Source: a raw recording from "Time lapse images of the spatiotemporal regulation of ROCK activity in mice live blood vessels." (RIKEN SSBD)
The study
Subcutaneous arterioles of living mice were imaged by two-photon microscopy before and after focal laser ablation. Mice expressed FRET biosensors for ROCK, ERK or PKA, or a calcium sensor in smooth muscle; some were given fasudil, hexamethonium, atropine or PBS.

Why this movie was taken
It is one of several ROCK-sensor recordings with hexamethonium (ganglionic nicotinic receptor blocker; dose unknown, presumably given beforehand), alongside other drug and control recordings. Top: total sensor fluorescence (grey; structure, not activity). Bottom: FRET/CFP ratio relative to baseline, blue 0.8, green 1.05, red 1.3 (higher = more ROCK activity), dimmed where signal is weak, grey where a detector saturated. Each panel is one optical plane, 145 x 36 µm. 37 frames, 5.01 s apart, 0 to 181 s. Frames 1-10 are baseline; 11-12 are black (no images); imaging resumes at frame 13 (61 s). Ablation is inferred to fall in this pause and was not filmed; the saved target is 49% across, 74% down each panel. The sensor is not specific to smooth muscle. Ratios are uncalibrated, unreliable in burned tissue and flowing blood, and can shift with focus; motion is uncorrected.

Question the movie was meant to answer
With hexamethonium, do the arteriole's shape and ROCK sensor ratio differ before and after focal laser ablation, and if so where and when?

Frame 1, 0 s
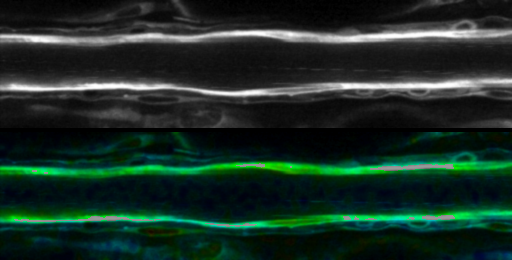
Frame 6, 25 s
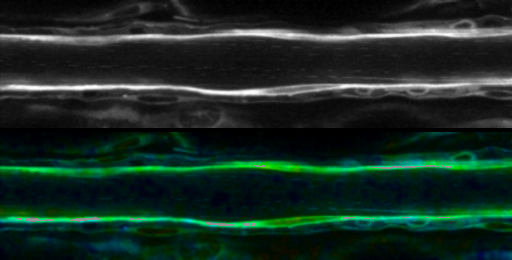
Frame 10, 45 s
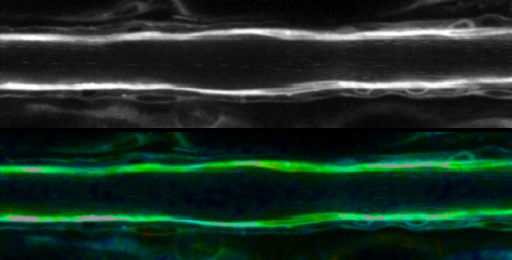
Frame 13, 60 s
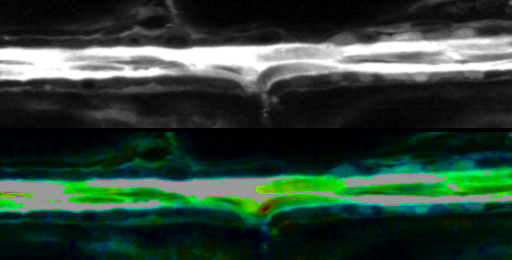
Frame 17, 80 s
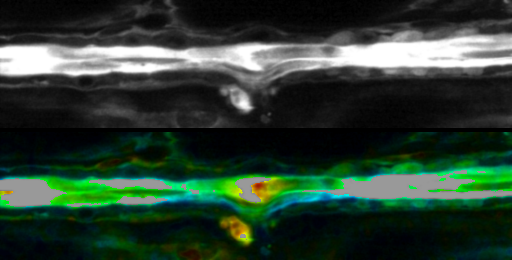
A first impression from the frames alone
The spindle-shaped cell beside the target may go from highest-ratio to lowest-ratio wall while staying structurally present as a bent, tethered profile. Seen: at baseline (0-45 s) the spindle has a slightly higher ROCK-sensor ratio than nearby wall. After ablation the downstream low-ratio limb covers nearly the same axial stretch (about 53-68% across). A curved, dim-centred profile arches from the wound into the wall there and still fluoresces to 181 s. The low ratio develops over about 65-100 s and is not full-blown at 60 s. Inference: this may be one elongated cell, perhaps endothelial, anchored in the wound and undergoing a cell-bounded loss of ROCK signal (ROCK inactivation, phosphatase release, ATP loss or sensor failure). The notes describe the low wall but do not link it to this pre-identified cell. Cell identity across the pause is not proven.

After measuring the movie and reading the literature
Low ROCK signal flanks wound, ignoring cell outline
After a laser wound in one small artery, the wall on both sides of the burn slowly lost ROCK-sensor signal; a stretch that had started slightly high fell the most, but the loss ran gradually past that cell's former end instead of stopping there.

What could not be tested comes first: no raw channels, dead sensor, endothelial marker or membrane-integrity dye exist for this movie. Cause and cell identity therefore stay open.

A dim-centred spindle, 22 um long, lies in the lower wall just past the ablation target, with ratio 1.04-1.06 against 0.95-1.00 in wall just beyond, also at equal brightness. After the unfilmed ablation an arched, dim-centred profile occupies about that stretch. The wall there falls to 0.99 at 60 s, 0.90 at 85 s and 0.86-0.88 after about 95 s. Brightness-matched far wall stays near 0.97-1.00. The fall is present in the display in this one event.

Part of the evidence favours the first reader. Relative to baseline, the spindle stretch changes most, -0.167 against -0.121 upstream, and the change is half over 3-6 um past the old spindle end. But the loss is not shown to be cell-bounded. It fades over 18-24 um, with a jump of only 0.04 at the spindle end; wall beyond still loses 0.104. An upstream limb without such a spindle falls over the same minute to a lower final level, 0.85, and has the only sharp edge (jump 0.113). The arched interior still reads 1.07/1.02 at 60 s, the outer rim is always lower, and the wound-side tip is hot, up to 1.3. A second dim, high-ratio luminal profile at 60 s makes identity uncertain.

Other movies give mixed support. Wall beside the wound clearly falls in 2 of 5: hexamethonium 8c and atropine. Hexamethonium 5c falls on one side, 1.04 to 0.96; PBS shows no sustained fall; fasudil flanks rise. None of 5 shows a high spindle turning low. The two comparable spindles, 40-45 um from wounds in fasudil and PBS, rose, along with their fasudil control wall.

Best account, about 70%: a wound-centred loss in injured wall that includes the spindle stretch. Whether ROCK is lost, the cell runs out of ATP, or the sensor leaks or fails is untested. That the lining is endothelium is inferred from ring-shaped muscle profiles outside it.

Could processing have made this? Hue decoding, smoothing and the single plane can blur cell edges, and constriction can bring new cells into focus. Saturated pixels were excluded, which removes the brightest wall. These limit the boundary test more than the fall itself; an optical cause keeps about 15%.

The source paper was not found and the record does not mention this. The nearest work opened concerns calcium in the first ring of neighbours after endothelial laser injury. What remains new is the slow ratio loss itself, in few movies.

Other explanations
1) Spindle-bounded loss in one cell: about 15%. For: largest change in that stretch, midpoint 3-6 um from its end, similar shape afterwards. Against: gradual fading over 18-24 um, loss at x 344-368 of -0.104, upstream twin limb, hot tip; 0 of 5 repeats.
2) Pure optical artefact (focus, new cells in plane, neighbouring debris, saturation): about 15%. For: constriction moves the wall by about 20 px, limbs adjoin very bright debris, raw data missing. Against: matched-brightness wall stays 0.97-1.02, opposite wall does not fall, upstream edge is sharp and lasting.
3) Identity question, compatible with any of these: the arched profile is another cell or a fold (about 35%). For: two unseen frames and a second dim high-ratio luminal profile (x 258-335, y 48-62, about 1.1) in frame 13. Against: the arch adjoins the lower wall and its first interior values, 1.07/1.02, resemble the old spindle.
4) Sensor damage or leak instead of signalling, within the best explanation: roughly even odds. The fasudil flank rise in one movie does not settle it.

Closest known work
Nearest: PMC13738708 (opened, only abstract text available): laser injury to endothelium, a distinct response in the first ring of neighbours, vasoconstriction in vivo. Same: wound-centred zones in vessel lining. Differs: calcium and phosphatidylserine; no ROCK sensor. Left as new: a slow, lasting ROCK-sensor ratio fall in wall flanking the wound, mechanism unknown. PMC11548655 (opened): ROCK FRET sensor in fibroblasts, activity follows calcium; no vessels or wounds. PMC5112504 (opened): FRET mice in vivo, arteriolar endothelium recognised by slender nuclei, negative-control sensor mouse; ERK in bladder. PMC7383902 (opened at keywords): FRET-mouse review, no arteriole or vasospasm passage found. PMC4188025 and PMC11406265 (not opened): arteriole calcium FRET; laser injury of capillaries.

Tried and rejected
Brightness confound: not sufficient. Comparing final levels only: revised after baseline subtraction, which moved the downstream midpoint from x 384-387 to x 350-358 and made the spindle stretch the largest fall. Counting fasudil as a repeat: withdrawn; its target fell 1.00 to 0.91 but the flanks rose. Rim tracing: approximate, jumps at x below 276, above 325 and in frames 14 and 26-31. Landmark registration: inconsistent (-6.6, -21 px), discarded. Sigmoids before frame 20: unusable. Atropine upper-wall trace: erratic, 0.89-1.01, not counted. Fasudil spindle reaches the display ceiling, so its rise is a lower limit; its control wall also rose, 1.00 to 1.09-1.10. PBS spindle: median rise small (1.00-1.07 to 1.10), upper decile 1.08-1.12 to 1.28.

